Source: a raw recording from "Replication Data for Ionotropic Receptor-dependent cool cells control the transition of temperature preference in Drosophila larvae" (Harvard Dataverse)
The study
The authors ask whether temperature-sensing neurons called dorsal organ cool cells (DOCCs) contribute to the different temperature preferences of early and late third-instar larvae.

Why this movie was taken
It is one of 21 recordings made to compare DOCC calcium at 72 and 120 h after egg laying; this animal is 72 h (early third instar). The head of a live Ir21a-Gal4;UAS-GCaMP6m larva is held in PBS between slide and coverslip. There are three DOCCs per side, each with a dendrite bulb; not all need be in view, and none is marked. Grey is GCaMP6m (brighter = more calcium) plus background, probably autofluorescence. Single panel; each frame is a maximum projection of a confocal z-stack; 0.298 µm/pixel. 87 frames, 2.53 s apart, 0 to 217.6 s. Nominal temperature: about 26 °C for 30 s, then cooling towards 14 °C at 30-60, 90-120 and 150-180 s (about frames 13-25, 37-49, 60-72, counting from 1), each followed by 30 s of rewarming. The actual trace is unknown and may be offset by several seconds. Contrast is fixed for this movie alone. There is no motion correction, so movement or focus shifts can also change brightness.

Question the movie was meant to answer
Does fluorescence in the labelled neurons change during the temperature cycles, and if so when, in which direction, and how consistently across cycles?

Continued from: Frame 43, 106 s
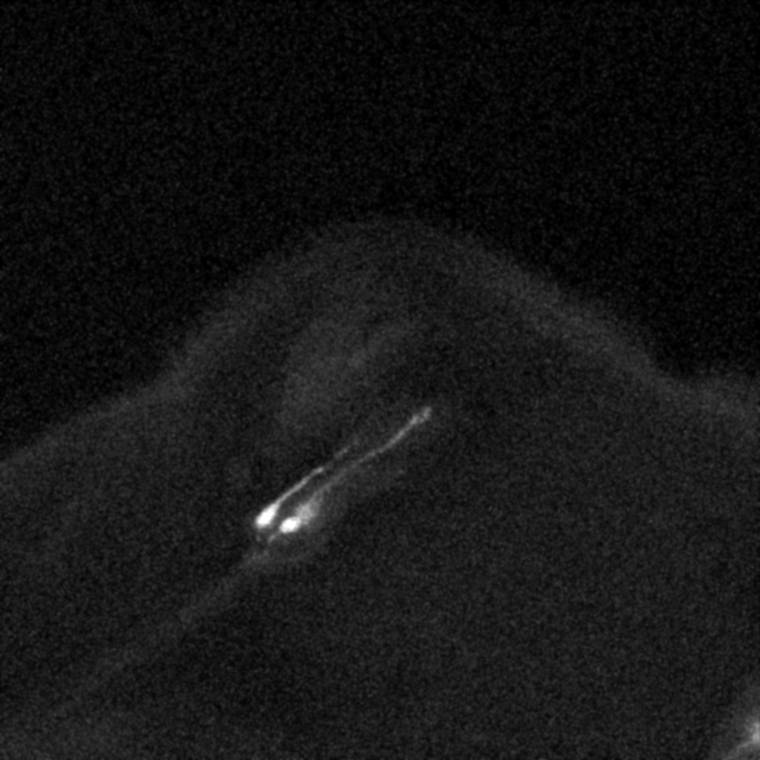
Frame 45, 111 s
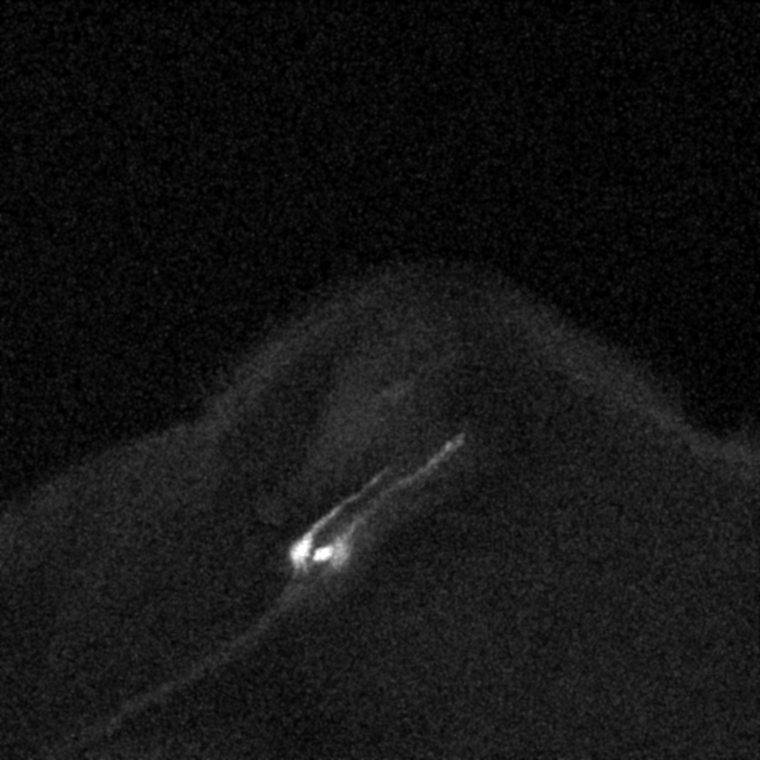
The cool cells keep their calcium high about 21 s after the second nominal cooling began, as they did at the same phase of the first cycle (51 s), but at a lower level. Both leading somata still have near-saturated cores some 12 s after the cluster became intense, yet smaller ones than at 51 s. Cold-driven entry therefore probably continues to offset clearance, with no clear fall within this stretch, although saturation could hide a small sag. The weaker second response may reflect desensitization or bleaching.

The axon bundle returns as a thin, continuous strand at 109 s and stays traceable at 111 s, and the third soma regains some signal. Their fading at 106 s was therefore mostly defocus, as suspected.

By 111 s the head has shifted again, so the three somata lie almost side by side, as they did at 46 s, and the third remains dimmer. The smeared edges behind the cells probably reflect movement during the z-stack rather than new calcium in the axons. The opposite cluster has left view, so only this side can now be followed.

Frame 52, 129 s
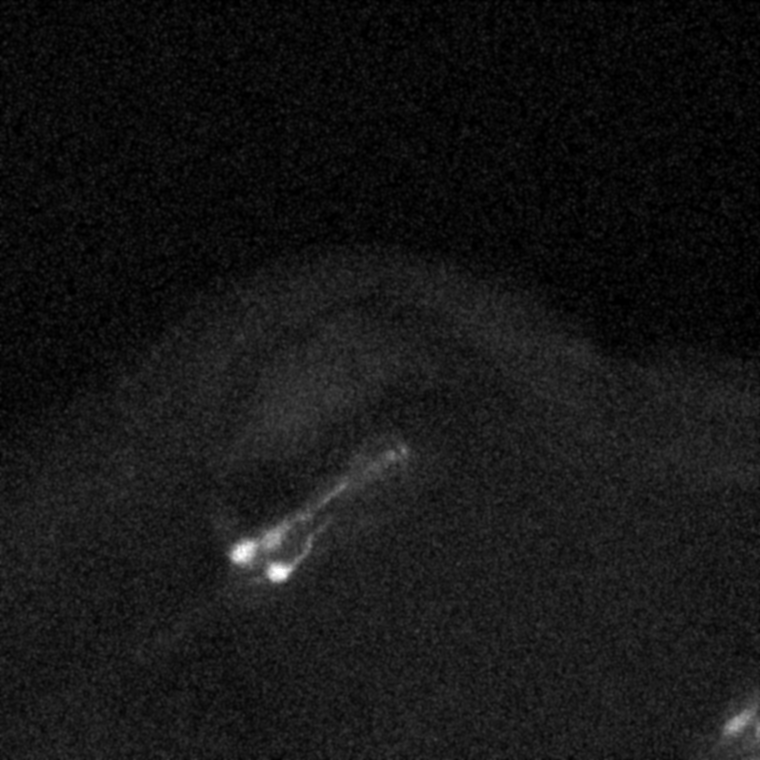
The cool cells again carry high calcium past the end of nominal cooling at 120 s and into the first 9 s of rewarming, just as they did at 68 s in the first cycle. Both leading somata stay bright, and the third remains dimmer even when it lies clear of them. A delay that repeats fits sample temperature lagging the nominal schedule, or cold still driving the cells, better than chance. The opposite cluster is also bright as it returns to view at 129 s, so high calcium at this phase is bilateral.

The turning head separates the cells enough to show that the second leader sends its own dendrite curving around the third soma. Part of the process seen earlier beside the third cell therefore probably belongs to this leader.

At 129 s the somata look rounder and the axon bundle nearly disappears, as at 68 s. This probably reflects the head tilting out of focus, perhaps in step with temperature, rather than axonal calcium loss.

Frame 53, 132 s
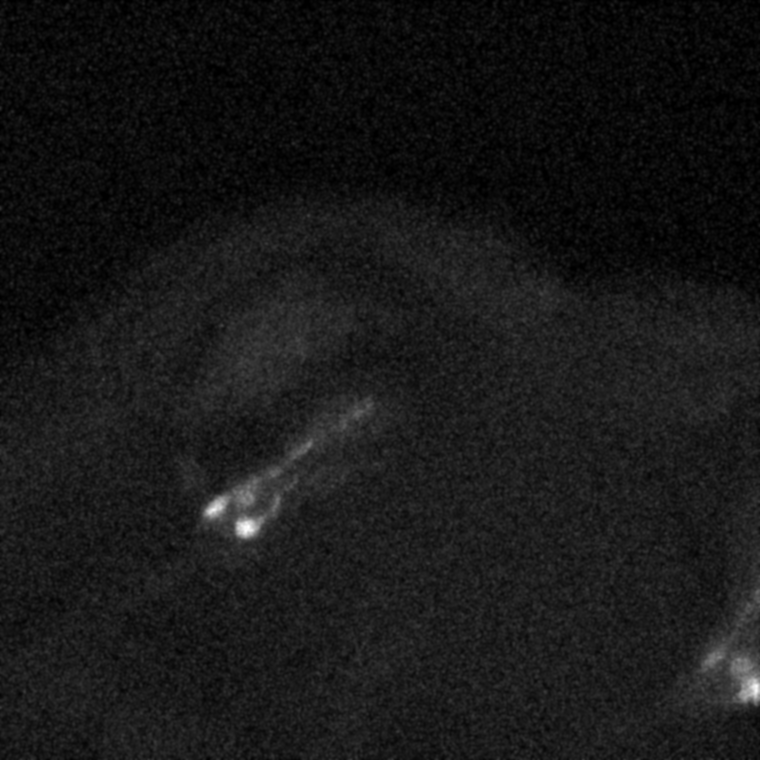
The cool cells may be starting to switch off, about 12 s into nominal rewarming. Both leading somata keep bright cores, but these are slightly smaller and less intense than at 129 s, and the third soma and the dendrites fade too. The first cycle's drop came at a similar phase, around 73 s, so reduced cold-driven entry with continued calcium clearance is plausible. The head has moved, however, and the paired swelling has blurred into one soft tip, so defocus could explain much of this small change.

The same movement brings more of the opposite cluster into view. It now appears to hold three bodies: one bright, one intermediate and a dimmer, rounder one, with a dendrite running forward. This fits three DOCCs per side, and unequal signals on both sides would favour real differences between cells in calcium or reporter level, although the cluster is cut off and its focus differs. Its brightness shows that calcium remains raised there, with no clear shut-off yet.

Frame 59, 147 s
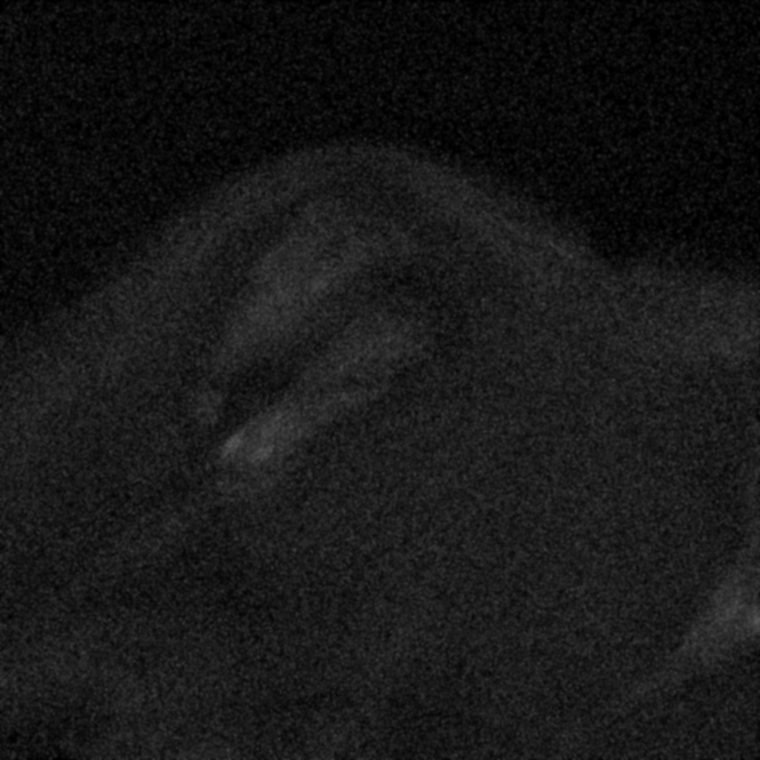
The cool cells switch off for the second time, and calcium falls in all the labelled cells in view to well below its level before the first cooling. The two leading somata lose most of their signal between 132 and 139 s, then settle slowly into a faint glow barely above the ganglion tissue by 142-147 s. That shape fits warming removing the cold-driven entry while pumps clear calcium, with GCaMP6m's own decay probably shaping the tail. The final level is about the same as at 91 s, after the first rewarming. A repeated floor of this kind fits warming holding calcium entry low better than steady bleaching, which should have lowered it further.

The drop at 132 s now looks like a real start to shut-off: the dendrites are thin and sharp at 134 s even as the somata dim, and the pose is fairly steady from 137 s, so defocus cannot explain the loss. The third soma, ahead of one leader, has less to lose and nearly matches it by the end. The opposite cluster dims in parallel, though it is partly cut off.

As at 73-91 s, the decline comes 12-25 s into nominal rewarming, so the off-response repeats. A faint strand, probably the axon bundle, remains traceable despite low calcium, suggesting its visibility depends largely on pose.

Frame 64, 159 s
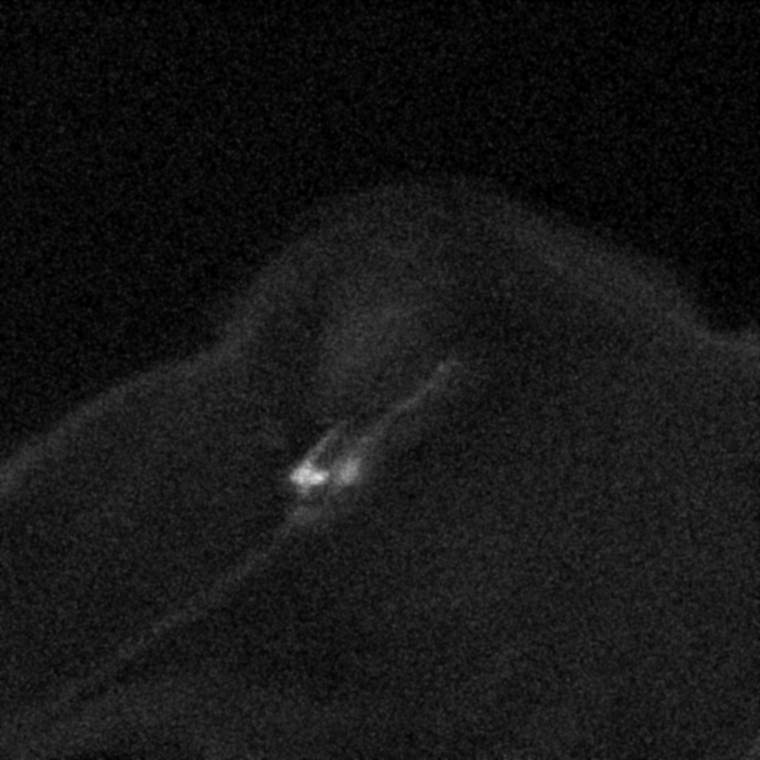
The cool cells switch on for a third time, so calcium has now risen near the start of every nominal cooling period. From 147 to 154 s the somata stay in the faint glow left by rewarming, with no rise in the first few seconds after nominal onset. By 157 s the head has shifted and the cluster looks rounder but hardly brighter. By 159 s one wide, two-lobed body is bright, probably the leading soma with its neighbour or a smeared copy of itself, while the body ahead of it has risen less. The dendrites and axon bundle stand out again. The ganglion tissue does not brighten with them, which favours calcium entry, although the movement probably sharpens the step.

Clear rises at about 33, 96 and 159 s fall progressively later against the schedule, about 63 s apart, but the two falls, half complete near 75 and 134 s, came only about 59 s apart. A thermal cycle simply stretched beyond 60 s would have delayed both, so it does not explain the late rises. The cells may be starting from a lower calcium level, may need more cooling to respond again, or may be following a sample temperature that has drifted warmer; without the trace this is a guess. As at 35 s, the early response is unequal between cells. The opposite cluster leaves view, so bilateral onset cannot be tested here.

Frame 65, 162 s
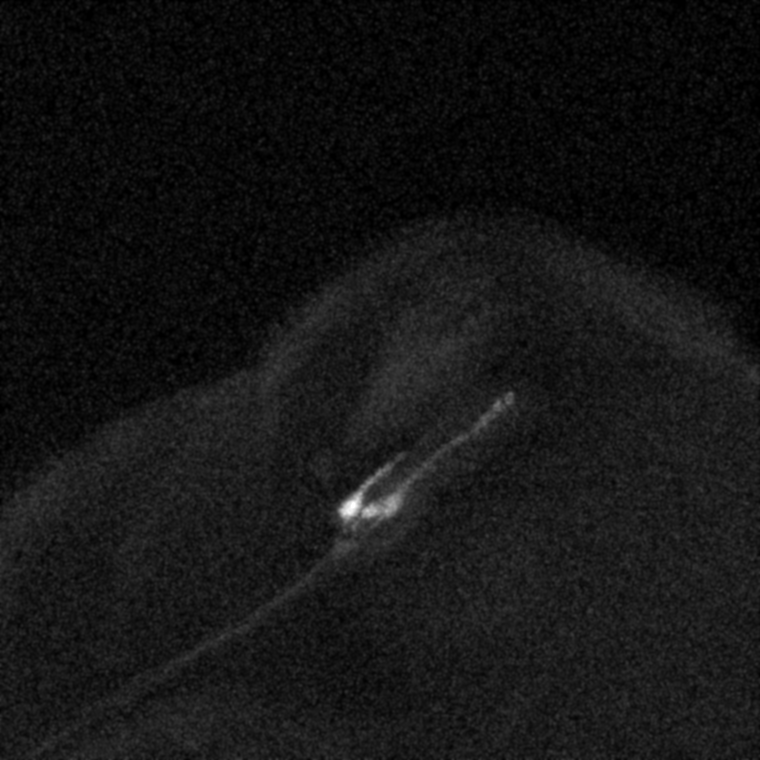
The cool cells carry their third response into the cooling ramp, with calcium still rising rather than falling back after a brief pulse. The leading soma brightens further between 159 and 162 s and now just reaches display saturation, over a far smaller core than in either earlier cycle. The cluster resolves into three bodies: this leader, a second close beside it, and a third at the base of the dendrite leading to the paired swelling.

The second and third bodies are both clearly dimmer than the leader, with the second only somewhat brighter than the third, so the earlier ranking of two strong cells and one weak cell is not clearly repeated yet. The second cell may still be loading, as at 35-38 s, or be poorly focused.

Both dendrites, the paired swelling and the axon bundle sharpen together as the head settles. That is probably mostly reduced motion blur, which may also add to the leader's gain, although continued calcium entry could contribute to both.

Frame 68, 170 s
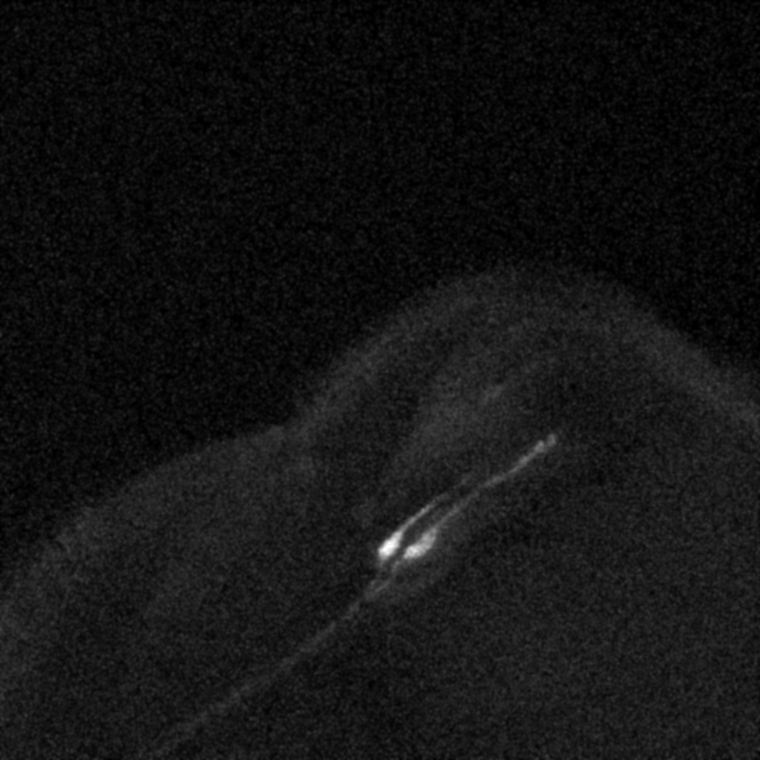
The cool cells hold high calcium 11 s after the third clear rise, repeating the plateau of the first two cycles in shape but not in size. The leader stays bright from 162 to 170 s with little change, so cold-driven entry probably still matches clearance. Yet it now barely touches display saturation, where in the first two cycles both leading somata had broad saturated cores. The third response is therefore weaker than the second, as the second was weaker than the first. Desensitization is plausible, but reporter bleaching, focus or milder cooling of the sample could do the same.

As the head turns, the second and third somata line up along the dendrite axis and merge into one elongated body. Its rear part, probably the second leader, reaches roughly three-quarters of the first leader's brightness by 170 s, while the front part, probably the third cell, stays dimmer. The earlier ranking thus seems to be returning; the second cell may have finished loading, but overlap and better focus could also produce the gain.

The leader's dendrite now fades close to its neighbour, where the two tracts converge, before the paired swelling. Two axons again join behind the somata, so the bipolar layout stays readable while calcium is high.

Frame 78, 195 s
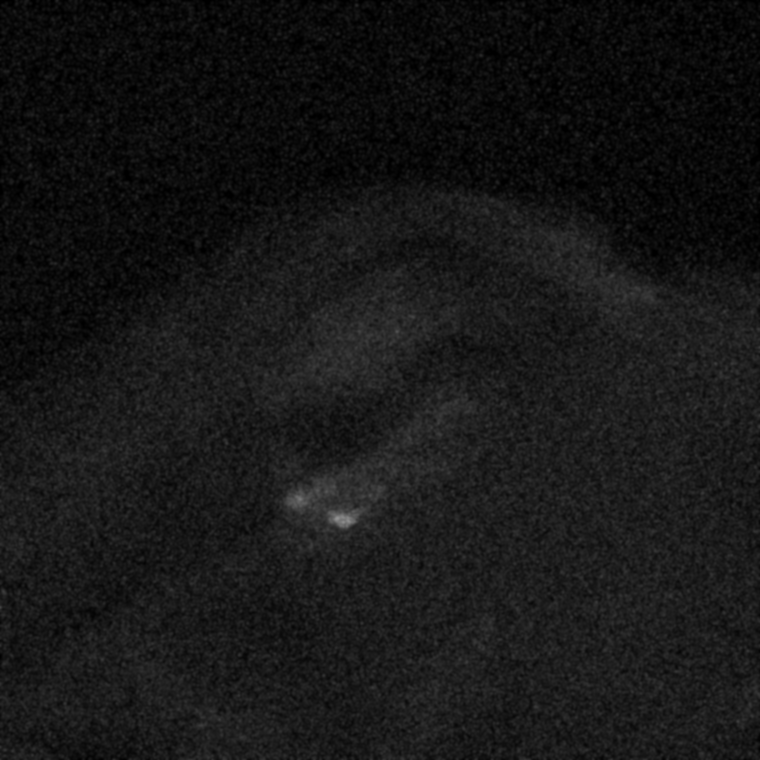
The cool cells hold their third plateau through the end of nominal cooling at 180 s, then probably begin switching off about 10-15 s into rewarming. Both leading somata stay bright to 187 s. The first dims by 190 s while the second keeps a bright core, and by 195 s both have lost most of their signal. This phase matches the two earlier shut-offs, so warming removing cold-driven entry while calcium is cleared is the likeliest cause. However, the head shifts strongly by 195 s and the dendrites blur into a haze, so defocus probably exaggerates the fall and may explain why the first leader faded sooner.

Between 182 and 187 s the elongated body separates into a bright second leader and a dimmer third soma, restoring the earlier ranking in all three cycles. The second leader's dendrite again curves around the third cell, as at 129 s. The axon bundle also fades again in early rewarming while the somata are still bright, favouring a recurring tilt of the head over axonal calcium loss.

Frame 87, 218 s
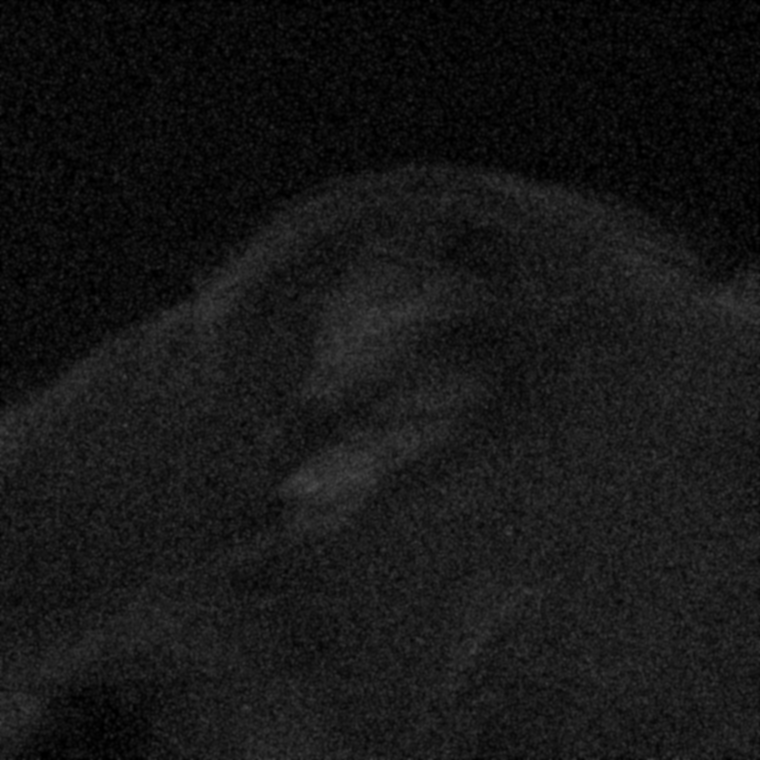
The cool cells complete their third switch-off, and calcium settles again at the low floor left by each rewarming, below the level the animal started with. The two leading somata, still distinct at 195 s, dim through 197 s to faint spots by 202 s. From 207 s they are barely separable from the ganglion tissue, and the dendrites and bulbs no longer stand out. Warming has probably ended cold-driven entry, leaving pumps to clear calcium while GCaMP6m decays. The tissue outlines sharpen as the cells dim, so defocus explains less of the 195 s fall than I suggested. The opposite cluster, back in view, also fades between 202 and 213 s, though it is cut off.

All three cycles therefore show calcium rising soon after nominal cooling begins, a sustained plateau, and a fall 10-25 s into rewarming. The responses shrink from cycle to cycle. Saturation hides the true size of the earlier peaks, but the leaders' saturated cores shrank from broad to barely present, and the unsaturated third soma also weakened. Desensitization and bleaching both remain possible. The cells stay quiet to 218 s, with no fourth cooling scheduled; even at the earlier 63 s spacing, another rise would not be due until about 222 s.

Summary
Dorsal organ cool cells are bipolar sensory neurons that report cooling to the larval brain. In other work, cooling excites them through Ir21a with Ir25a and Ir93a, and the depolarization raises calcium. Here GCaMP6m reported a steady, moderate calcium level during warm rest (0-28 s). A small rise was visible at 30 s, and calcium then rose steeply by 33-35 s, 96-99 s and 159-162 s, near the start of each nominal cooling period. Each rise became a plateau lasting through nominal cooling and about 10 s into rewarming. Entry driven by falling temperature or by cold itself probably balanced clearance. Calcium began falling around 73, 132 and 190 s and by about 91, 147 and 207 s had settled well below its starting level, probably as warming ended entry and pumps removed the ion. The plateaus became weaker and shorter from cycle to cycle. Three somata became resolvable, two bright and one dimmer, with dendrites running toward bulbs and axons joining behind. The probable opposite cluster brightened and dimmed in parallel whenever it was in view. Head movement repeatedly changed focus.

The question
Yes. Fluorescence rises around cooling and falls during rewarming, in the same direction in all three cycles. Compare rest (0 s) with the first two plateaus (51 and 101 s), the third (162-187 s), and the low floors after rewarming (91, 147 and 218 s). The tissue does not brighten with the cells, and the opposite cluster behaves alike, so movement alone cannot explain this. Direction and repeatability are clear, but size is not constant: the leaders' saturated cores shrink from broad to barely present, and the unsaturated third soma is about a quarter weaker in the second cycle and weaker still in the third. True peak ratios are hidden by saturation, the real temperature is unknown, and head movement distorts the steps. One 72 h animal cannot test the age comparison.

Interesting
1. High-calcium periods shorten, lasting about 43, 37 and 33 s at half height: rises come about 63 s apart but falls only 58-59 s apart. Two other 72 h larvae from the same dataset shorten in the same order (about 44, 33, 29 s and 37, 28, 24 s), and their responses also shrink. The cells could be desensitizing, or the sample could be drifting warmer under a shared protocol; bleaching could lower the peaks but would not by itself shorten a period measured at half height. The shortening is fairly secure, its cause is not; record local temperature and repeat more cycles in motion-corrected, unsaturated data.

2. The somata are fainter after rewarming (91, 147 and 218 s) than at initial rest (0 s), on both sides of the head, and two other 72 h larvae show the same. The drop appears with the first rewarming and changes little afterwards, which argues against steady bleaching. Warming may suppress resting calcium entry below its steady level, or the sample may have started cooler than the temperature it later rewarmed to. Confidence is moderate for the drop, low for the cause. Add a calcium-insensitive red reporter and hold the temperature at 26 °C after rewarming.

3. One soma stays dimmer than its two neighbours through most of each plateau, and the opposite side is also unequal. Other work describes two A-type DOCCs and one B-type, which lies furthest forward, responds more slowly and carries less somatic IR93a (PMC11459462). The dim soma's forward position fits the B-type, but it rose early, by 35 s, so reporter level remains an alternative. The ranking is fairly secure, its cause is not; test by ratiometric imaging with graded temperature steps.

